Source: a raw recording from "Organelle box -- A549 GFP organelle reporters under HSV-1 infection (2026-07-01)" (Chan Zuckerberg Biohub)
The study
Live human lung adenocarcinoma cells (A549), each well carrying one GFP-tagged organelle marker, are left uninfected or infected with mCherry-tagged herpes simplex virus 1 (HSV-1) at MOI 3 and imaged on a spinning-disk confocal every 3 h.

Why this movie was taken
It is one of 9 uninfected control fields (well A4) for the ACTB marker; 16 fields in well B4 were infected. Nobody chose it for what it shows, so it may be uneventful. Four panels show one field. Top left: GFP-tagged ACTB (actin cytoskeleton), a maximum projection that may not span the cells' whole depth. Top right: label-free phase, one plane. Bottom left: the virus's mCherry channel, one plane; no virus was added to this well. Bottom right: Hoechst (DNA), one plane. There are 7 frames, at 0, 3, 6, 9, 12, 15 and 18 h after virus was added to the infected wells; 0.351 µm per pixel. Cells can move, divide or detach unseen between frames. Fluorescence has fixed contrast with gamma 0.7, and the brightest parts can saturate. Bleaching, drift and focus are not corrected. Fields of one well may overlap and are not independent replicates.

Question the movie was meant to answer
How do the ACTB signal, cell shape, cell number and nuclei behave over 18 h without virus, as a baseline for the infected well?

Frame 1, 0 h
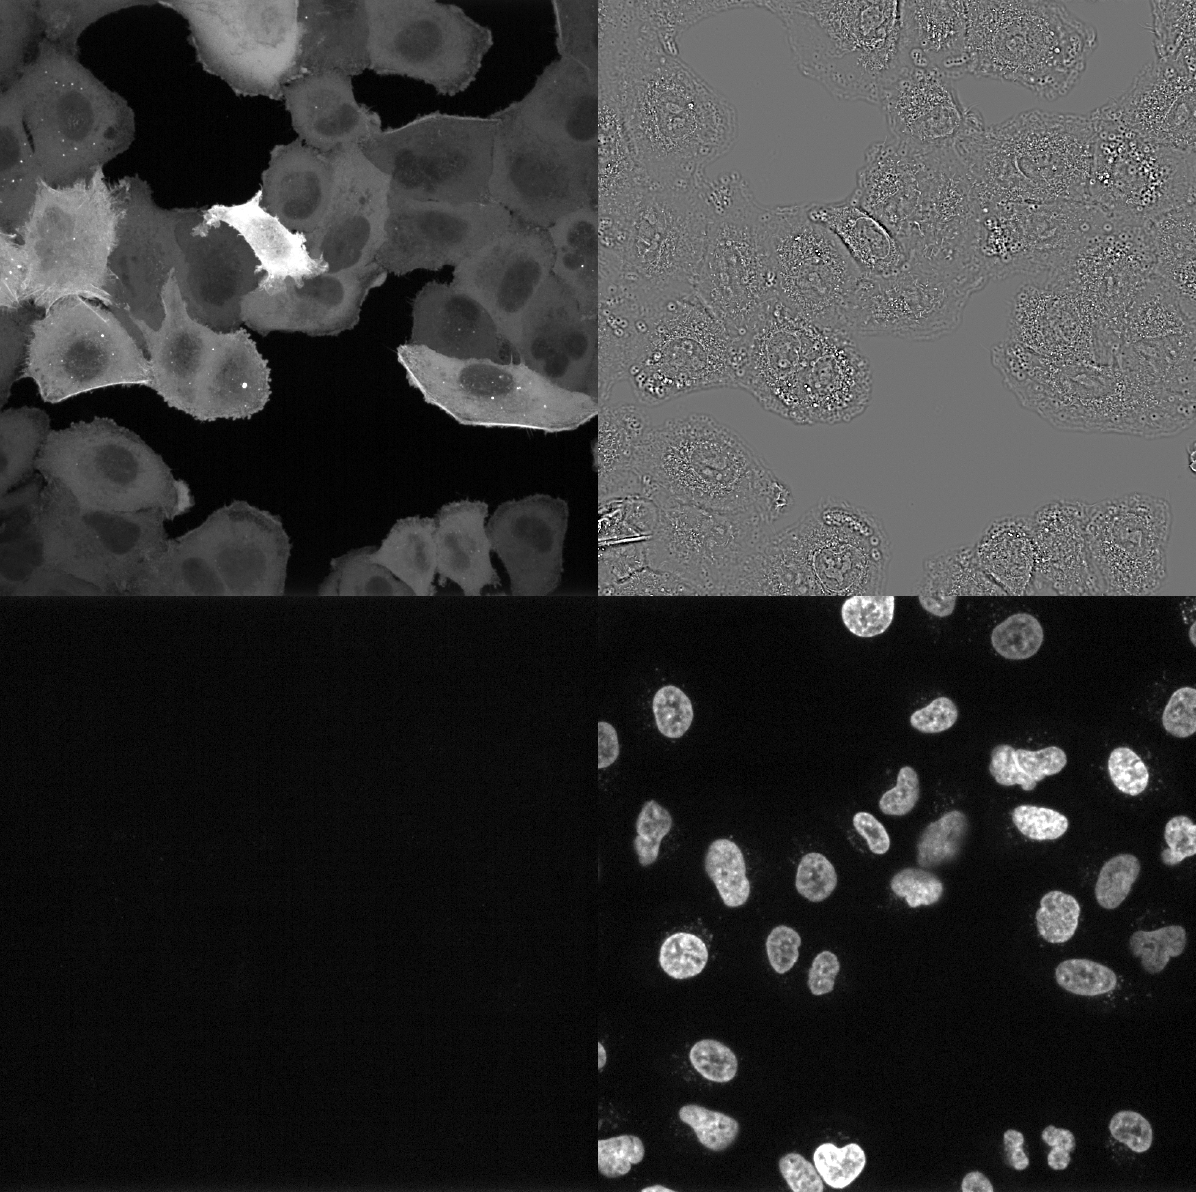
These A549 cells are lung epithelial tumour cells growing as flat, loosely joined islands, with open substrate over about 28% of the field. Each cell maintains a pool of actin monomer that it assembles into a contractile cortex, bundles and protrusions, and turnover of that pool lets it spread, crawl, hold its neighbours and round up to divide. GFP-ACTB reports both monomer and filament, so a diffuse signal is expected. HSV-1 is known from other work to remodel F-actin (PMC13431605), and this virus-free well shows what 18 h of culture does by itself.

At 0 h the cells are well spread and attached. GFP-ACTB fills the cytoplasm and is lower in most nuclei. Some free margins carry smooth, bright cables, probably contractile actomyosin bundles under tension, while others bear short spikes and ruffles that suggest active protrusion. Scattered puncta could be endocytic actin patches or aggregates of the tagged protein. Brightness differs widely between neighbours, most likely through unequal expression; one narrow, very bright cell with ruffled ends may also be thicker or contracted.

Just under 40 nuclei are in view, counting those cut by the field edge, and none is a condensed mitotic figure. Several are lobed or indented, as is common in aneuploid tumour lines. One large, dim cell in the right-hand island seems to contain two irregular nuclei pressed together along a bright seam. The mCherry channel is dark, as expected without virus.

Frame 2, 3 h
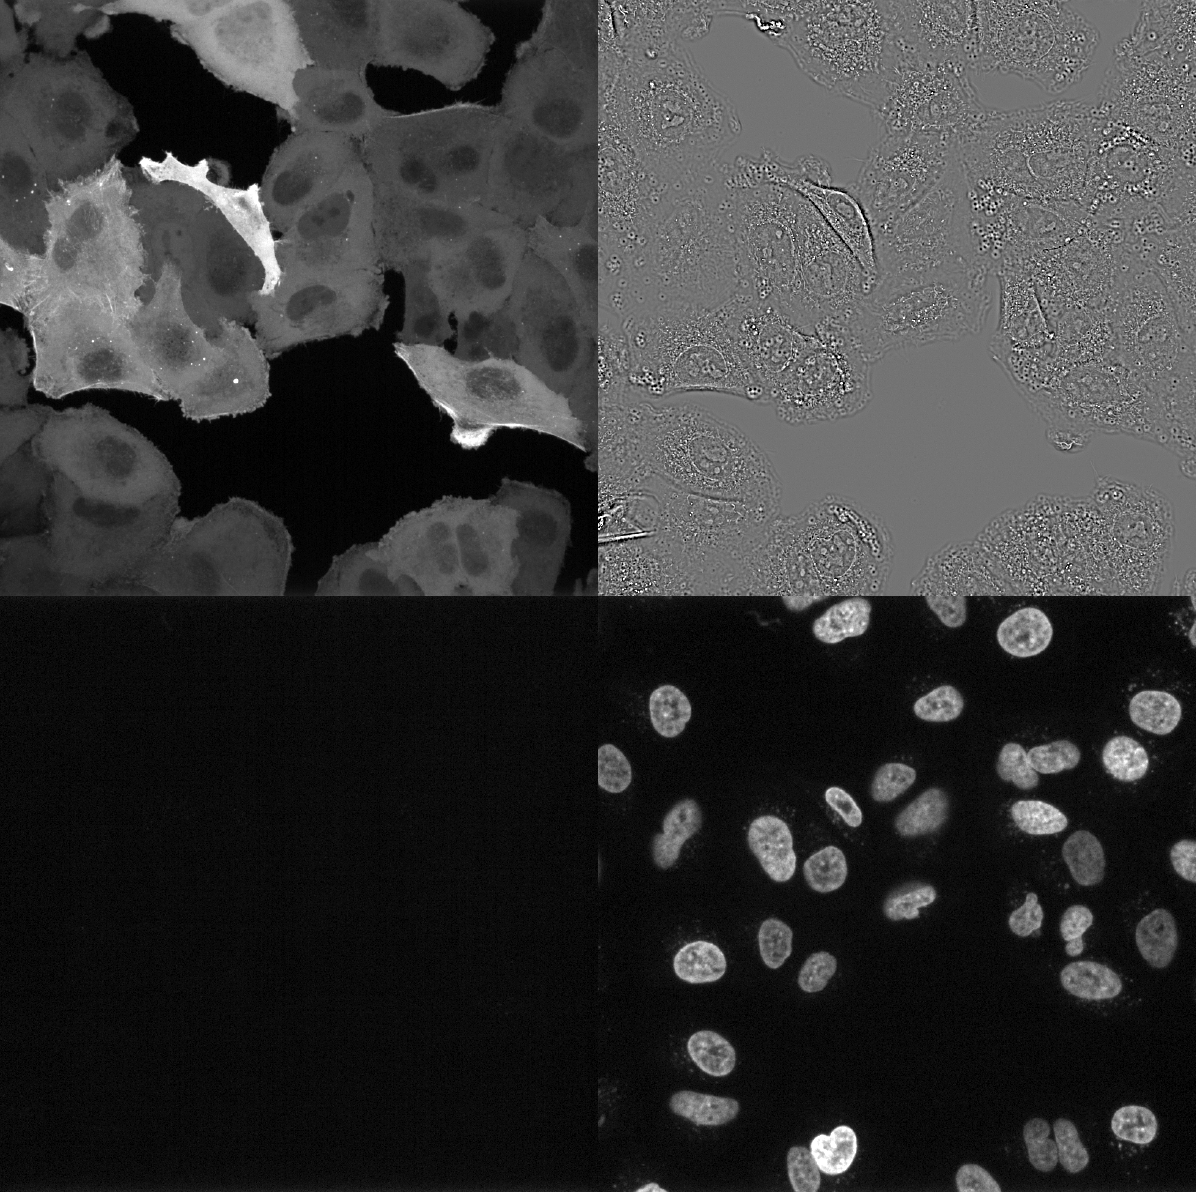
The islands are actively reshaping themselves, as a living actin cytoskeleton should with no virus present, and open substrate falls from about 28% to 22% of the field. The brightest ACTB cell has stretched into a thin arc along its neighbour, and the bright cell bordering the lower gap has pushed an actin-rich ruffle out of a margin that was a smooth cable. Probably local branched assembly has overcome tension there. ACTB otherwise keeps its diffuse cytoplasmic pattern.

A division has probably passed unseen in the right-hand island: one rounded nucleus has been replaced by two smaller, irregular nuclei with a phase edge between them. Each carries roughly half of the parent's Hoechst signal, as daughters should, although a single optical plane measures DNA only roughly. Near the lower border, two small lobed nuclei are now larger, smoother and side by side, and their cells are flatter. These are probably recent daughters re-expanding in early G1.

The large dim cell now shows its two nuclei as distinct touching bodies, with no cell border visible between them, fitting a binucleate cell. In a bright cell on the left, the lobed nucleus is deeply constricted and could be one body or two. No condensed mitotic figure appears, and mCherry remains dark.

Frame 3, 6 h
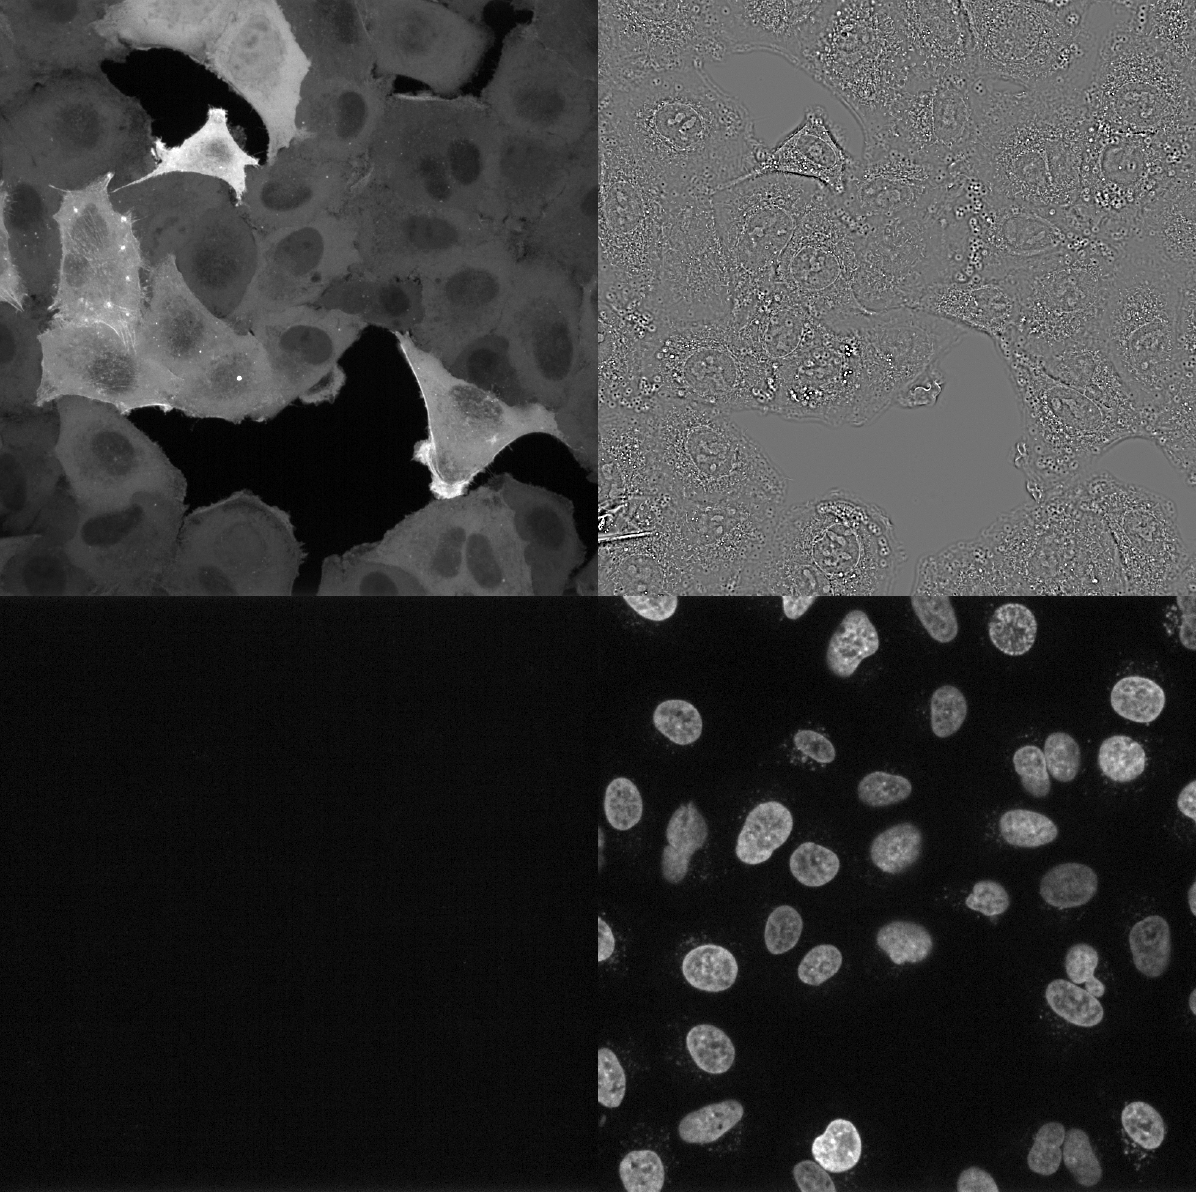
The A549 cells are crawling into open substrate and closing it, so the two central islands have merged and bare substrate is down to about 14% of the field. The cleft between them is gone: one cell carries its nucleus and a ruffled margin toward the lower gap, and a dim cell from the right-hand island bridges across under a smooth, concave edge, probably tensed by actomyosin. The upper gap has also shrunk.

The brightest ACTB cell has left its neighbour's flank for the upper gap, shortening into a polygon with a thin trailing process, probably a tail still anchored by adhesions. The bright cell beside the lower gap now concentrates actin ruffles at one tip, nearly reaching the lower island, with a straight cable along its flank. The bright cell with the constricted nucleus has narrowed, gaining marginal ACTB foci and fine spikes that may be retraction fibres.

The two irregular nuclei of the right-hand island, the suspected daughters, have moved apart, so they belong to separate cells; one is now the nucleus of the bridging cell. The pair near the lower border stays side by side. One round nucleus near the top has coarsely speckled chromatin, possibly early prophase. mCherry stays dark.

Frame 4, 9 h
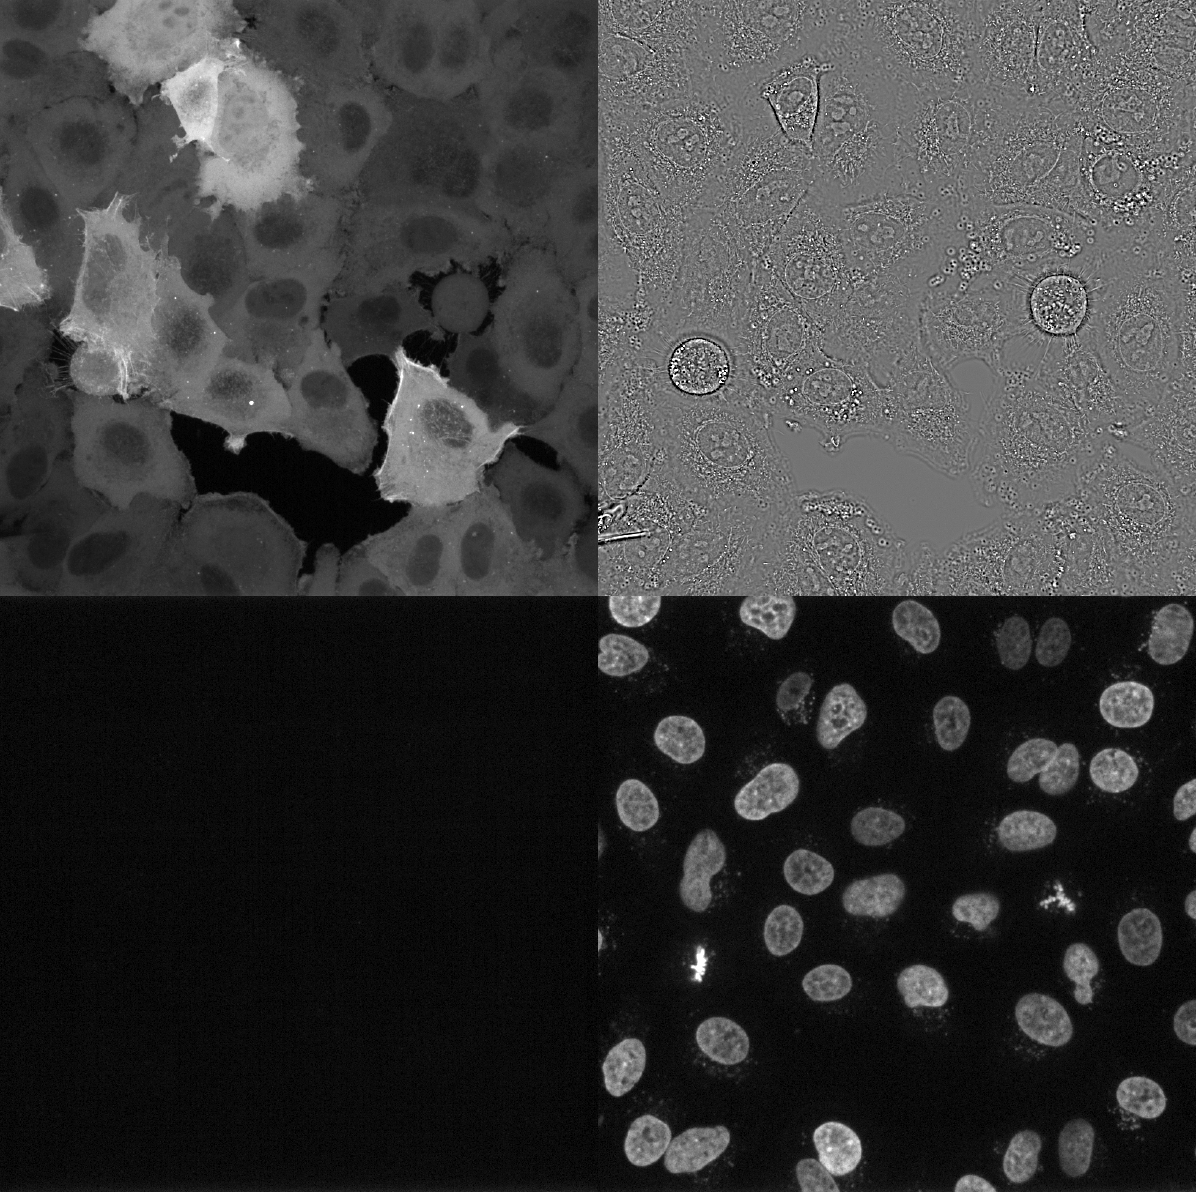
Two cells have rounded up for mitosis, and a third has probably divided, so this virus-free population is cycling. Both rounded cells appear in phase as refractile spheres still tied to the substrate by retraction fibres, which probably mark former adhesions and guide respreading. Cortical actomyosin tension and osmotic pressure usually drive this rounding. The bright cell below the constricted-nucleus cell now has its chromosomes in a compact bar, fitting metaphase seen edge-on. The right-hand cell is different: its chromosomes form three arms meeting at one point, with a few scattered outside. This is the shape expected when a multipolar, probably tripolar, spindle holds the chromosomes, although an unfinished prometaphase could resemble it in one plane. Gaps have opened around this cell as it rounded.

The speckled nucleus near the top has given way to two dim, smooth nuclei side by side with a new phase edge between them, supporting prophase at 6 h and a completed division since.

Meanwhile, spreading bright cells have sealed the upper gap. The bright cell beside the lower gap has exchanged its ruffled tip for a broad body touching the lower island. mCherry stays dark, so rounding alone cannot indicate infection.

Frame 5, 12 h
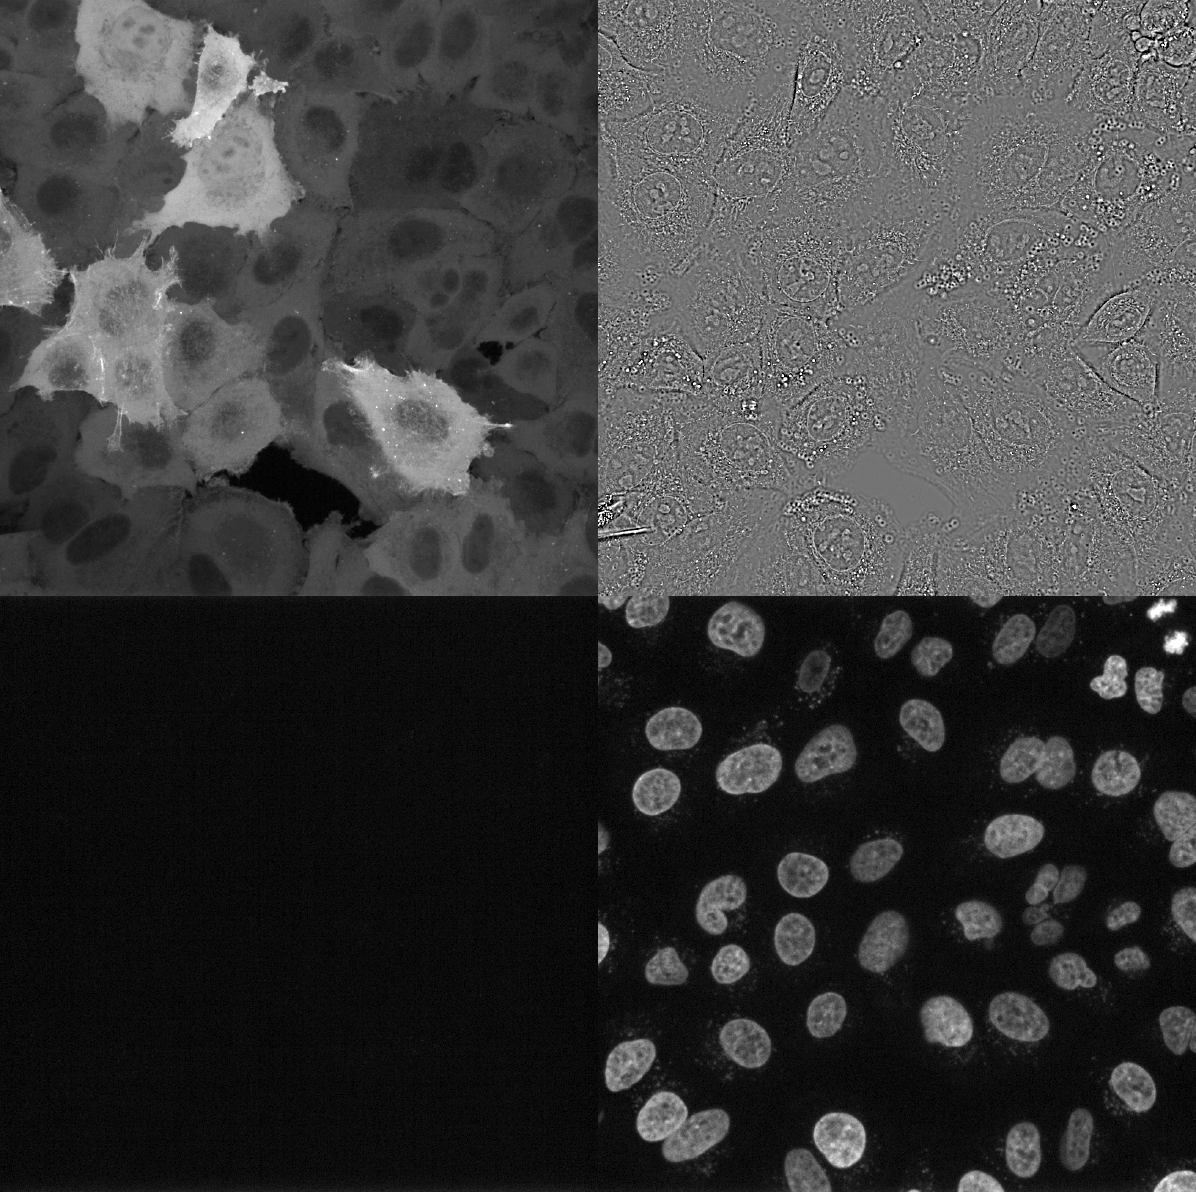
Cell division now dominates this virus-free field, with one normal outcome and one probably abnormal. The bright metaphase cell has divided: two small nuclei sit in flattened, ACTB-rich daughters that have respread within 3 h. The right-hand cell with the three-armed chromosome figure has also flattened, but a cluster of at least four small, dim, unequal nuclei occupies its place, apparently in one cell, since no clear border can be seen among them. That fits a multipolar division whose cytokinesis failed, which in other cells is a known route from tripolar mitosis to polyploidy (PMC13325660). Mitotic slippage, or borders too faint to see, remain possible.

Near the upper right corner, two condensed chromatin masses under rounded cell bodies fit late anaphase or telophase. Three other interphase nuclei (below that pair, near the top, and beside the abnormal cell) have each given way to two smaller ones, probably unseen divisions.

Growth and spreading are nearing confluence: open substrate is down to about 1.5% of the field, the gaps around the right-hand cell are almost closed, and the lower gap has shrunk behind ruffled margins. The left bright cell's nucleus is now a continuous hook, favouring one lobed nucleus. mCherry remains dark, so multiple small nuclei can arise without HSV-1.

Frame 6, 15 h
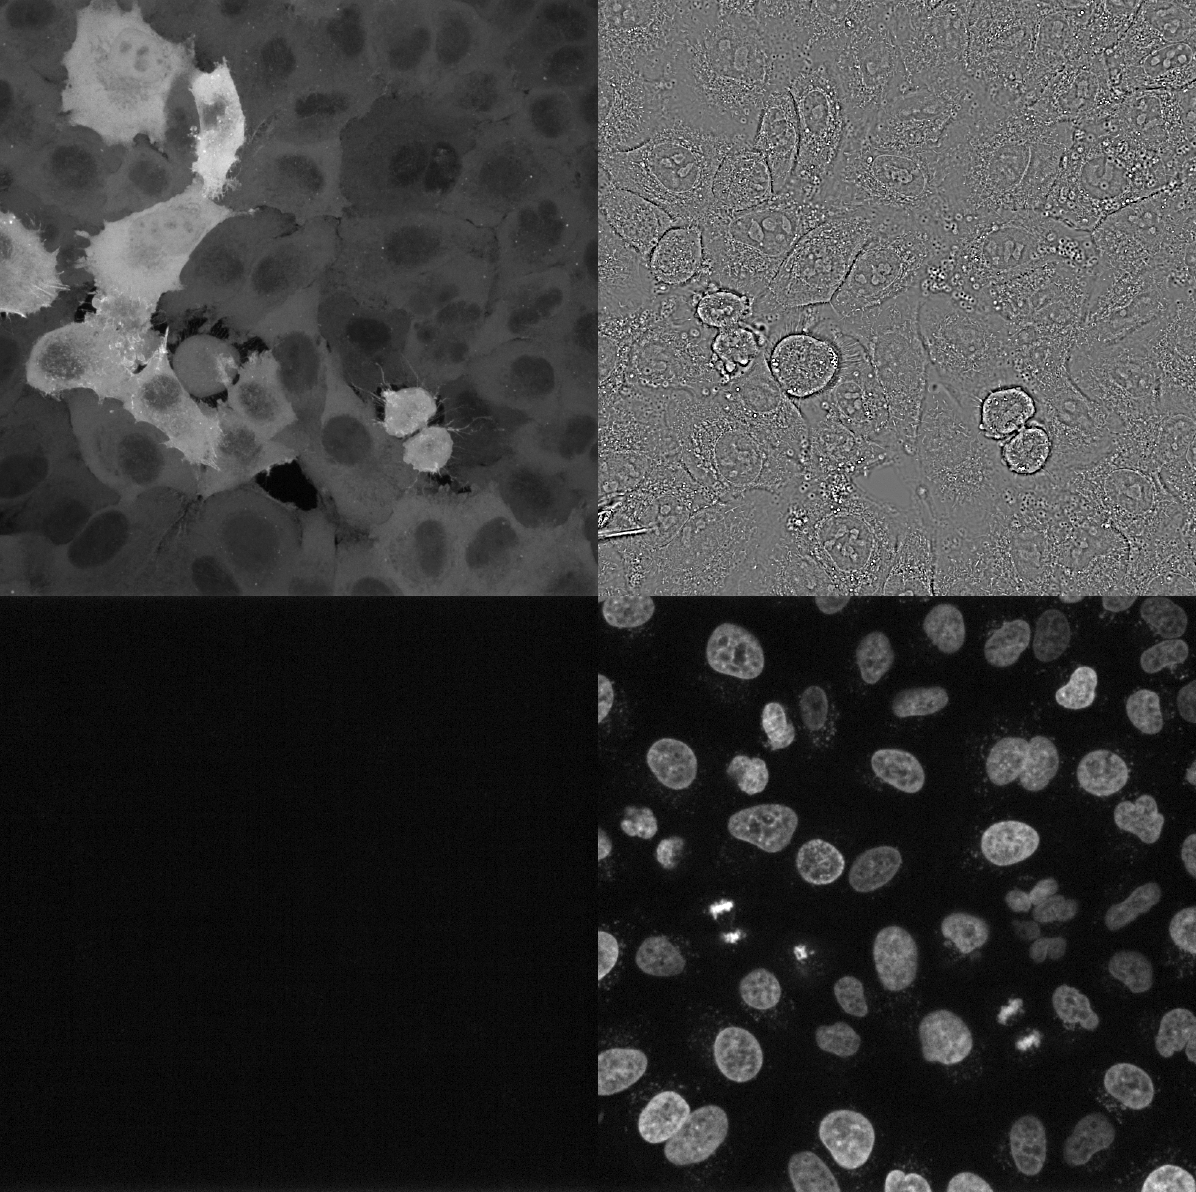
Division has peaked so far, with three A549 cells caught in M phase and rounding reopening gaps in a nearly confluent sheet. The bright cell beside the lower gap has become two touching spheres, each with a condensed chromosome bar, fitting late anaphase or telophase with furrowing. Long ACTB-positive retraction fibres still tether it. The cell with the hooked nucleus has likewise separated its chromosomes, so an irregular nucleus did not prevent division; its bumpy surface may be blebbing as the cortex contracts. Beside it, a smooth sphere holds one compact chromatin spot, probably a mitotic figure partly out of the Hoechst plane. Above them, a round nucleus in a still flat cell has turned coarsely speckled, possibly a further cell entering prophase.

Three more single nuclei have each given way to smaller pairs, two at upper left and one above the lower gap, probably completed divisions. The upper-right daughters have decondensed their chromatin. The cluster of small nuclei persists in a flat, attached cell, so the suspected faulty mitosis has not visibly killed it. The lower gap keeps shrinking, and mCherry stays dark.

